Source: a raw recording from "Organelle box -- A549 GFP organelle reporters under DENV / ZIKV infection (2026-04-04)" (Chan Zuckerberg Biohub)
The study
Live A549 human lung adenocarcinoma cells, each well carrying one GFP-tagged organelle marker, were imaged in 3D every 6 h on a spinning-disk confocal under three conditions: uninfected, Dengue-virus-infected and Zika-virus-infected.

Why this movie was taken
It is one of nine fields from the Zika well (D6) of the PEX3 line, part of a collection that lets organelles be compared across conditions. Dengue (D5) and uninfected (D4) fields share its layout and fixed contrast. Left: GFP-tagged PEX3, marking peroxisomes, as a maximum projection that may not span the whole cell depth (gamma 0.7; brightest parts can saturate). Right: label-free phase, one plane, reconstructed from brightfield. Scale 0.352 µm per pixel, each panel about 210 µm wide. Five frames at 0, 6, 12, 18 and 24 h after the first; filming began a few hours after virus was added, dose not given. No channel shows which cells are infected. Cells can move, divide or detach unseen between frames. Bleaching, drift and focus are uncorrected. There is one well per condition, and fields may overlap, so they are not independent replicates.

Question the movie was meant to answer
Do the peroxisome signal (amount, brightness, distribution) and the cells' number and appearance in phase change over 24 h in the Zika-treated well, and if so, how?

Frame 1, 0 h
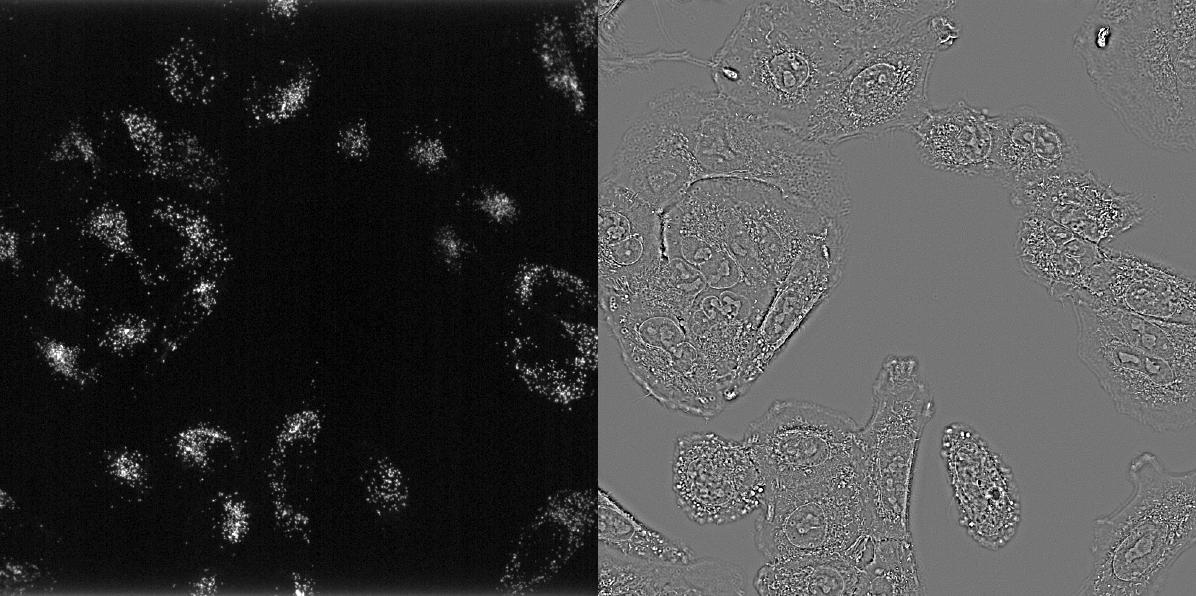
These A549 cells are lung adenocarcinoma epithelial cells, and each carries many small peroxisomes that oxidise very-long-chain fatty acids, handle hydrogen peroxide and help make ether lipids. PEX3 sits in the peroxisome membrane and docks PEX19, which delivers newly made membrane proteins, so the tag reports the organelles themselves. Peroxisomes also carry MAVS, an adaptor for antiviral signalling. In other work, flavivirus capsid proteins bind PEX19 and infection lowers peroxisome number. Zika virus replicates on rearranged ER, so the test here is whether peroxisome abundance and layout, and the health of the cells, shift over a day.

A few hours after virus addition, the peroxisome population looks intact: cells hold separate puncta, densest beside the nucleus and thinning toward the edges, and in several cells curving around an area without signal, probably the nucleus. Brightness and spread differ between neighbours, which probably reflects variable tagged-PEX3 expression and cell thickness as much as biology. Most cells are flat and attached, with clear nuclei and nucleoli, in a tight colony and looser chains with open substrate between them. Two cells, one rounded and one isolated and elongated, are coarsely granular; stress or early infection are possible, but nothing here identifies infected cells.

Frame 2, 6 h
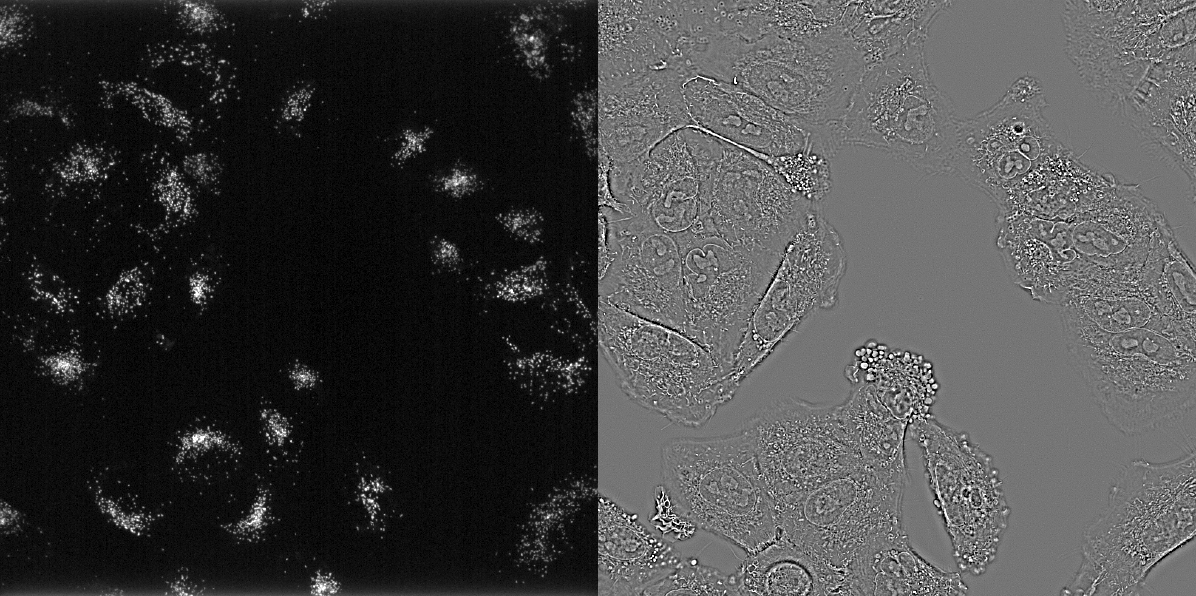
The peroxisome population holds steady over these six hours while individual cells move and reshape. PEX3 still marks many separate puncta of similar brightness in a similar number of cells, so there is no sign of broad peroxisome loss. In the lower group the puncta form crescents beside clear nuclei, a layout that probably follows cell spreading and organelle positioning along microtubules rather than infection.

A few cells look unwell. One at the top of the lower group is covered in large, bubble-like blebs, consistent with early death or severe stress, yet a compact cluster of puncta remains at its position. A small granular cell sits at the colony margin, and a shrivelled fragment beside the lower group has little PEX3 signal. Whether Zika caused this is unknown, as A549 cultures also lose cells without virus. The rounded granular cell from 0 h is no longer evident; a flat cell now occupies nearly the same place, so it may have spread, though it could have been replaced. The isolated granular cell remains attached, with a scalloped edge.

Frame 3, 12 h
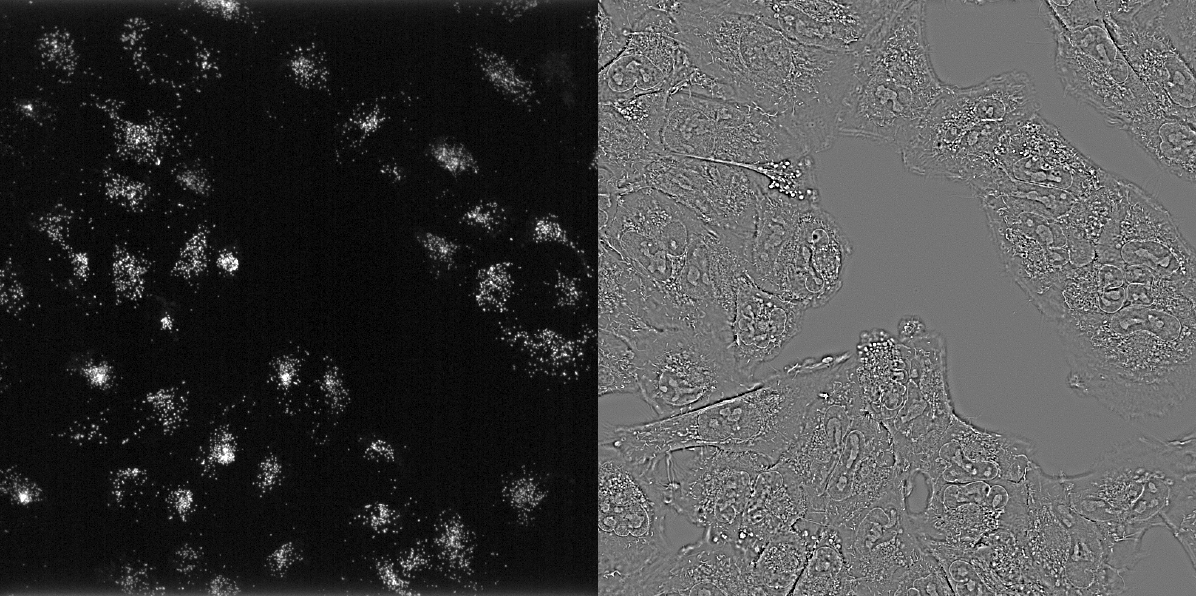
The cells are closing open substrate while their peroxisomes persist and begin to draw together. The lower group has spread and joined cells on both sides, and more cells, with more separate PEX3 clusters, occupy the lower field. Division and migration could both contribute, but six-hour gaps hide which. More PEX3-marked cells therefore need not mean more peroxisomes per cell.

Within cells, several broad crescents have given way to compact patches, some with a bright core beside the nucleus. The typical radius holding half of a cluster's signal falls from about 4.9 to 3.7 µm, against about 4.3 µm in uninfected fields at the same hour. Those fields are similarly filled, so crowding alone is a weak explanation. Inward transport along microtubules is likelier, and several patches sit in the hollow of an indented nucleus. In other work, Zika gathers microtubules into a cage around the nucleus (PMC10766649), which could do this, but no marker here shows it.

Two small, coarsely textured cells at the left colony's edge, where an elongated cell lay, carry dense clusters; they may be its daughters.

A vesicle-rich cell remains where the blebbing one was, still with bright puncta, so if it is the same cell, its death is not confirmed. The granular marginal cell also persists. There is no widespread cell loss.

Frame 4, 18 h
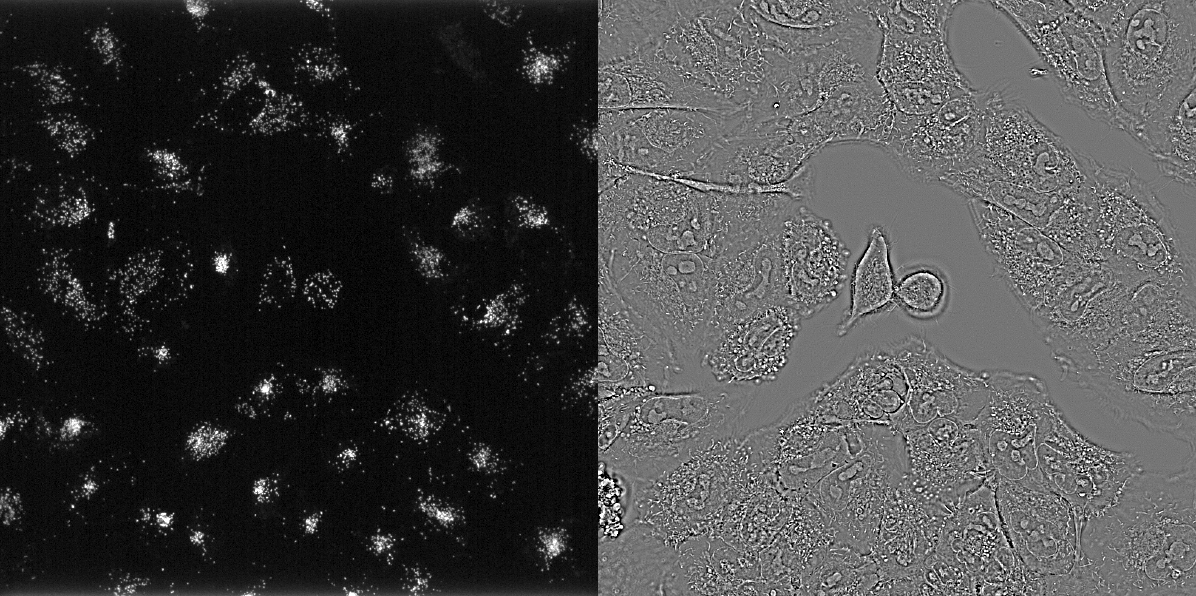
The monolayer keeps spreading, most cells keep abundant peroxisomes, and in many of them the peroxisomes are now packed tightly beside the nucleus. Nearly half of the PEX3 clusters have a bright core, up from about a quarter at 12 h and against about one in six in uninfected fields at this hour. The tightening is strongest in the lower group, whose front has broadened into the open substrate. Total PEX3 signal has not fallen, so this is redistribution rather than loss. It remains cell-specific: the two coarse-textured cells at the left colony's edge keep compact clusters, while cells behind them spread puncta widely.

Two new cells, one rounded and one tapered, touch each other in the gap that was empty at 12 h. They could be recent daughters, cells that crawled in, or detached cells settling again; the gap between frames hides which. Peroxisomes are scattered through the rounded cell, densest near its rim, and are sparser in the tapered one. Uninfected fields also contain touching rounded cells with scattered puncta, so this shape does not indicate infection.

The vesicle-rich cell is no longer recognisable; flat cells occupy its place. The granular body of the marginal cell has gone as well. A thin ridge now runs there with few puncta along most of its length, so whether that cell stretched, detached or died is unresolved. A coarsely granular, highly refractile cell now appears at the left border; it may be dying, its cause unknown.

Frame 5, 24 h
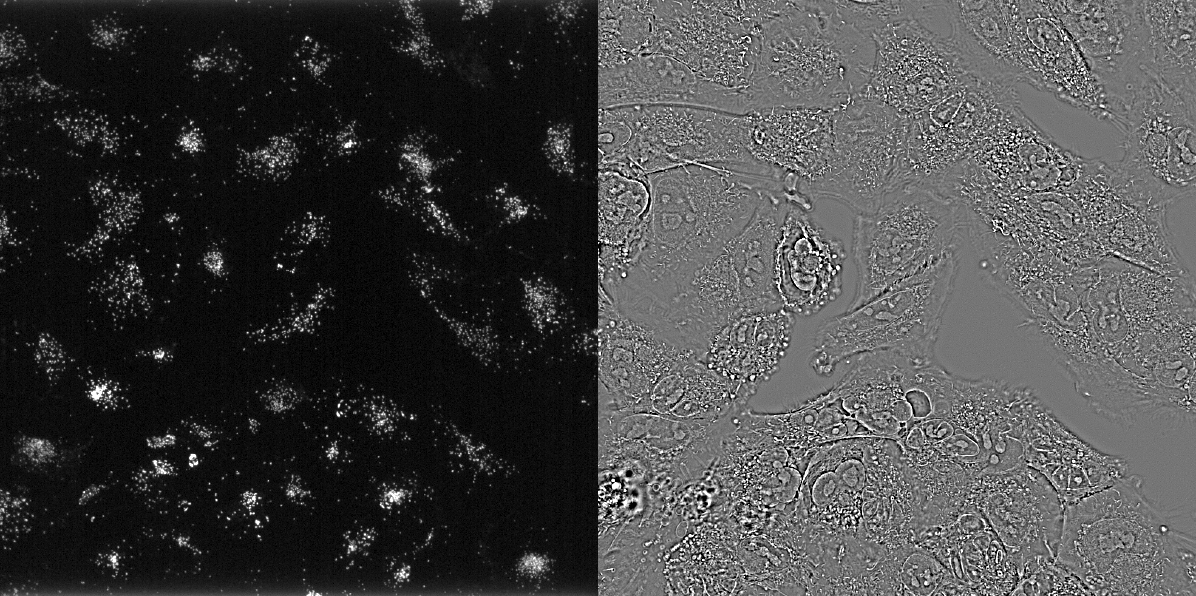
The pair in the gap has probably flattened and joined the colonies: two adherent cells with clear nuclei now bridge the space. Their peroxisomes spread with them, into a loose cluster in one and a long band in the other. This fits recent daughters or resettling cells and argues against the earlier rounding being death.

Most cells still carry abundant puncta, and total PEX3 signal has risen by about a quarter since 0 h as cell cover grew. Signal per area of cell falls modestly, by an amount that overlaps the fall in uninfected fields, so there is no general PEX3 loss. Clusters remain tighter than in those fields, though fewer have bright cores than at 18 h. Of the two coarse-textured cells, the lower keeps a compact cluster, while the upper's has loosened and dimmed as its outline thickened and its texture coarsened, perhaps through stress.

Coarse, dark granular patches now extend from the left border into the lower group, with irregular PEX3 clumps nearby, one a small, bright ring. Dying cells, engulfed debris or local infection damage could explain them. A clear, sharply rimmed space about 10 µm across has also opened at that group's front, either a vacuole or a gap between cells. Coarse refractile patches also increase in two other Zika fields but stay sparse in the uninfected ones. That association fits virus-linked damage, but with one well per condition and no infection marker it does not prove it.

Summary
Peroxisomes break down fatty acids and peroxide and carry MAVS for antiviral signalling. PEX3 helps deliver their membrane proteins, so its tag follows the organelles. At 0 h, A549 cells in a tight colony and looser chains held separate puncta, densest near the nucleus. At 6 h this population was broadly unchanged, although one cell at the lower group's tip was heavily blebbed. By 12 h the cells had spread over open substrate and more PEX3 clusters were present, probably through division, migration or both. Many clusters tightened beside the nucleus, most clearly at 18 h, while some neighbours kept dispersed puncta. At 18 h two cells, one rounded, appeared in the gap; by 24 h they had probably flattened and joined the colonies, their peroxisomes spreading with them. Most cells still looked attached and peroxisome-rich, but coarse granular patches, irregular PEX3 clumps and a clear, rimmed space had appeared in the lower group. The colonies therefore kept expanding, with peroxisomes drawn inward and focal damage late on.

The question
Partly. Amount: total PEX3 signal rises by about a quarter while cell cover grows from roughly 60% to 90% of the field. Signal per cell area falls modestly, overlapping the fall in three uninfected fields, so no Zika-specific loss is seen. Distribution: the radius holding half of a cluster's signal shrinks from 4–5 µm at 0–6 h to about 3.5 µm at 18 h, and is 3.7 µm at 24 h, against 4.2–4.4 µm in uninfected fields at those hours. Two other Zika fields tighten less, so the effect is uneven. Cells: clusters become more numerous throughout, as in uninfected fields, so growth continues. In phase, coarse refractile patches increase by 18 and 24 h in all three Zika fields examined but stay sparse in the uninfected ones. These differences fit an effect of Zika, but with one well per condition, possibly overlapping fields and no infection marker they do not prove it. Projection, saturation and unsegmented cells limit measurement per cell.

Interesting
1. Peroxisomes compact beside the nucleus from 12 h, more than in equally filled uninfected fields, which argues against crowding as the sole cause. In other work, Zika gathers microtubules and ER around the nucleus (PMC10766649), which could carry peroxisomes inward. The clustering is clear, its cause unknown. Test: 3D segmentation with microtubule and viral envelope or NS3 staining.

2. At 24 h, irregular PEX3 clumps, one a small ring, lie near, but do not simply coincide with, the dark granular patches. They could be aggregated peroxisomes, pexophagy or engulfed debris. Confidence is low, since autofluorescence is possible and an uninfected cell can also hold dark granules. Test: image PEX3 with catalase, LAMP1 and a death dye, plus an untagged control.

3. PEX3 signal persists, although Zika lowers peroxisome number and PEX3 in fetal astrocytes and glioma-derived U251 cells, most strongly by 48 h (PMC6678468). Too few infected cells, too early a time or steady supply of the tagged protein could each explain this. Test: stain for viral protein and PMP70, and count peroxisomes in infected and uninfected neighbours to 48 h.

